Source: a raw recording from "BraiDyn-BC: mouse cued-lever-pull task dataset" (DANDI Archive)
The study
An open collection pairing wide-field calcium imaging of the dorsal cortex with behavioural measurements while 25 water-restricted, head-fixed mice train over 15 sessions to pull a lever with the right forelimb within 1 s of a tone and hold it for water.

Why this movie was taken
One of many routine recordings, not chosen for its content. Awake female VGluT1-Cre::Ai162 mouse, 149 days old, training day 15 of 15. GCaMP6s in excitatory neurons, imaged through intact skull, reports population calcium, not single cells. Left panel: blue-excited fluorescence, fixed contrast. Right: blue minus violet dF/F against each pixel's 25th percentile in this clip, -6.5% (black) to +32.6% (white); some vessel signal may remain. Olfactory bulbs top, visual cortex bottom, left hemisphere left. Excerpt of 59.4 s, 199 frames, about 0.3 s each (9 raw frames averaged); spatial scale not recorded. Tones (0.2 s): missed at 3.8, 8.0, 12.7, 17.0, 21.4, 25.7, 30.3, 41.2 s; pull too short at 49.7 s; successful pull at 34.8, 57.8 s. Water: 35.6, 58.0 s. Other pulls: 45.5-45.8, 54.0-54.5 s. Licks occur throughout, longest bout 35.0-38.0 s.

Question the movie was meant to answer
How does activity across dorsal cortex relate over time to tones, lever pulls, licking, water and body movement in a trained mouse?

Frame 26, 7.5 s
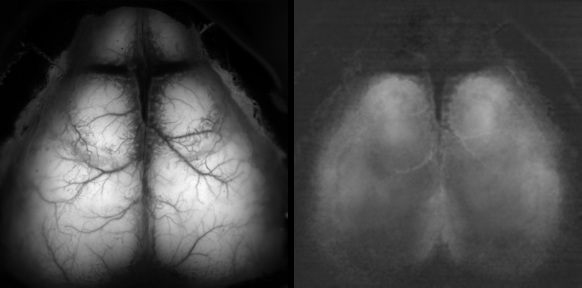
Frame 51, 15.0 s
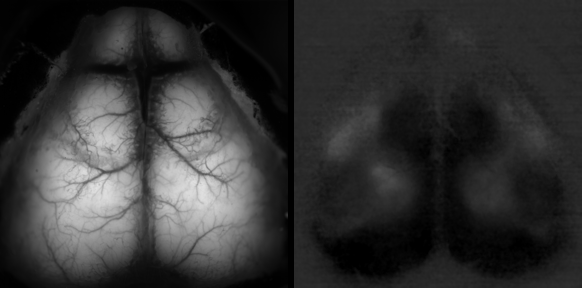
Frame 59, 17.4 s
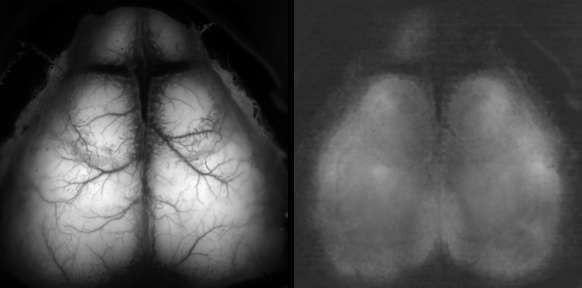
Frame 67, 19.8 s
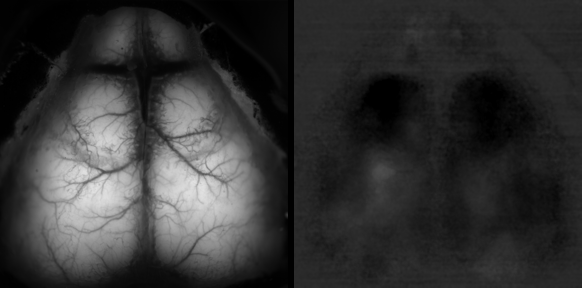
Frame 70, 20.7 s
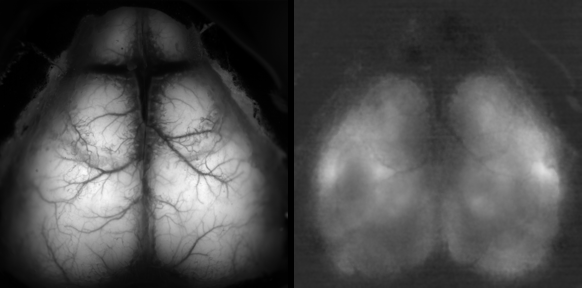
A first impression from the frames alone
Two bilateral networks repeatedly exchange dominance, and the frontal one tends to come before licking. Seen: medial frontal cortex and the lateral patches stand out while the strips or parietal patches are low (6.6, 25.8, 30.3, 34.2, 49.2 s). The opposite map appears around or after licking (13.5, 18.6, 27.0, 37.2, 55.8, 59.4 s). From the notes: frontal cortex leads the strips in the 1.2 s before 9 of 13 lick bouts. Inference: this could be a preparatory or withheld-action state that gives way to orofacial and postural drive, or a still-animal state that movement interrupts. The frontal state also occurs without licks (30.3 s), so it is not simply the start of a lick.

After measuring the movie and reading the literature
Frontal cortex peaks before touch cortex around licks
In one-minute movies from four mice, a frontal-plus-whisker-area pattern and a mouth-and-limb touch-area pattern take turns standing out around licks, but they are not true opposites: frontal cortex reached its peak earlier at 48 of 64 licks, and before licks it stood out mostly because the touch areas were quiet.

Two things the first reader implied do not hold. The networks are not true opposites, and a lick-specific frontal state was not demonstrated: matched on time since the last movement, the index was significant in 0 of 6 clips.

What is real is the pair of maps and their timing. In the main clip medial frontal cortex and a lateral patch in each hemisphere fluctuate together (raw r 0.83), while the strips group with medial parietal patches. The frontal-lateral versus parietal layout repeats in 5 of 5 other movies, four mice in all. The strips are less consistent: after global regression they are clearly negative to frontal cortex only in the main clip and other2. By position these are probably secondary/whisker motor with barrel cortex, against limb/trunk and orofacial cortex. That naming is inference, supported by published barrel-motor coupling.

With the global signal kept, the network averages correlate positively in 6 of 6 clips and turn negative only when it is regressed out, so that processing step produces the anticorrelation. In still frames of the main clip, frontal and strip signals are unrelated (r -0.08).

The turn-taking reflects timing. Frontal cortex peaks before parietal cortex at 48 of 64 licks, ties at 11 and is later at 5; by cross-correlation it leads in 4 of 6 clips. The network index falls with body movement in 6 of 6 clips, significantly in 5.

Frontal dominance over the strips exceeds shifted data before licks in 4 of 6 clips, but in the main clip this weakens to p 0.056 when signals are z-scored. There the strips and parietal patches are at their lows while frontal cortex is average. Touch areas are low before licks in 5 of 6 clips; frontal cortex is raised in one, the same mouse a day earlier.

Evidence for preparation remains. The index climbs toward lick onset in 4 of 6 clips, and the matched index is positive, though not significant, in 6 of 6. Tones, waiting and lick expectation share a 3-4 s rhythm and cannot be separated in these excerpts.

The source text describes the main ingredient for one session: secondary motor cortex recovers quickly after a pull while somatosensory cortex stays raised. The nearest finding is orofacial suppression with motor-area excitation while mice withhold a lick. This is a familiar pattern in a different task. Cause is untested: full sessions with the dataset's face video could separate whisking, stillness and preparation, and silencing would be needed for causality.

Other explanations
Not mutually exclusive.
1. Preparatory or withheld-action state. For: index climbs before licks in 4 of 6 clips; frontal late rise positive in 6 of 6 but p at most 0.05 in only 1 (other3, 0.050); matched frontal rise in other6; a published counterpart. Against: matched index significant in 0 of 6; frontal level not raised in 5 of 6; 10 of 16 frontal episodes in other6 have no lick; licks are mixed with a 3-4 s trial interval. About 15% as main cause.
2. Whisking or facial movement while the body is still, as source of the frontal-lateral fluctuations. For: raw frontal-lateral r 0.81-0.89, zero lag in 6 of 6 clips. Against: nothing measured; no whisker data here, and face movement before the lick sensor would also move the strips. About 45% for that part only.
3. Tone response or expectation. For: frontal 4.6 to 18.9% at the 30.3 s tone. Against: the episodes with a tone begin before it, although the search window favours that. About 10%.
4. Global-mean or percentile artefact: produces the anticorrelation (6 of 6 clips positive without it), not the maps or peak order.
5. Blood-flow or motion artefact: midline vessels brighten at pulls; patches are bilateral, off the vessels and present in blue-only data. Blood volume also alters blue light, so that test excludes only a subtraction artefact. Under 5%.

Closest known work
Nearest: PMC8285666 (Esmaeili et al.; opened at passages). Wide-field imaging in mice delaying a lick: orofacial sensorimotor cortex is transiently suppressed as secondary motor areas are excited, with spiking and optogenetic support. Same areas in a similar contrast before licks; differs in being whisker-cued and in showing real suppression. Left as new here: only the description of a similar contrast around mostly uncued licks in a lever task, without proof of suppression.
PMC12307678 (source; opened): secondary motor recovers sooner than somatosensory cortex after pulls; same timing idea, pull-aligned.
PMC4909937 (home-cage imaging; opened at passages): after global regression barrel seeds link to motor cortex and limb seeds to anterior motor regions; same layout, no exchange.
PMC5328594 (spike-triggered maps; opened at passages): barrel neurons link to barrel and motor cortex in both hemispheres; same layout, no task.
PMC7332290 (home-cage lick-withholding; opened at passages): maps for face, whisker and leg movement; global regression used for displayed maps.
PMC9671502 (self-initiated lever pulls; opened at passages): reduced body movement and slow cortical dynamics before pulls; warns that repeated pulls impose oscillations.

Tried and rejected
True opposition: rejected; raw network averages correlate +0.53 to +0.82 in 6 of 6 clips, still-frame frontal-strips r -0.08 main, +0.74 other6, +0.04 other2, +0.49 other3; frontal-parietal is also near zero or positive (other3 -0.06).
Frontal level raised before licks: 1 of 6 clips.
Lick-specific state after matching: index p 0.24, 0.17, 0.24, 0.13, 0.22, 0.24 in main, other6, other2, other3, other4, other5. The excess there is frontal, not touch-area, in other6 and other2, against my reading.
Index residual after global signal and its history: p 0.056, 0.000, 0.433, 0.056, 0.033, 0.994 in the same order.
Violet-subtraction artefact: rejected.
Touch areas peak higher than frontal: true of the averages in most clips but not other5.
Positive control: the shift test does detect low touch areas before licks (5 of 6) and the frontal rise in other6.
Processing: the anticorrelation can be produced by subtracting the global mean. The 25th-percentile baseline shifts each pixel's zero, so the sign of the raw index is not meaningful; shift tests and peak order do not depend on that offset. Averaging 9 raw frames (0.3 s) makes the ties in peak order and blurs onset. One-minute excerpts with rhythmic licks make circular shifts a weak null. GCaMP6s and lick-sensor delay mean 'before the lick' may include early movement. ROIs were hand-placed by symmetry; licks within a mouse are not independent.

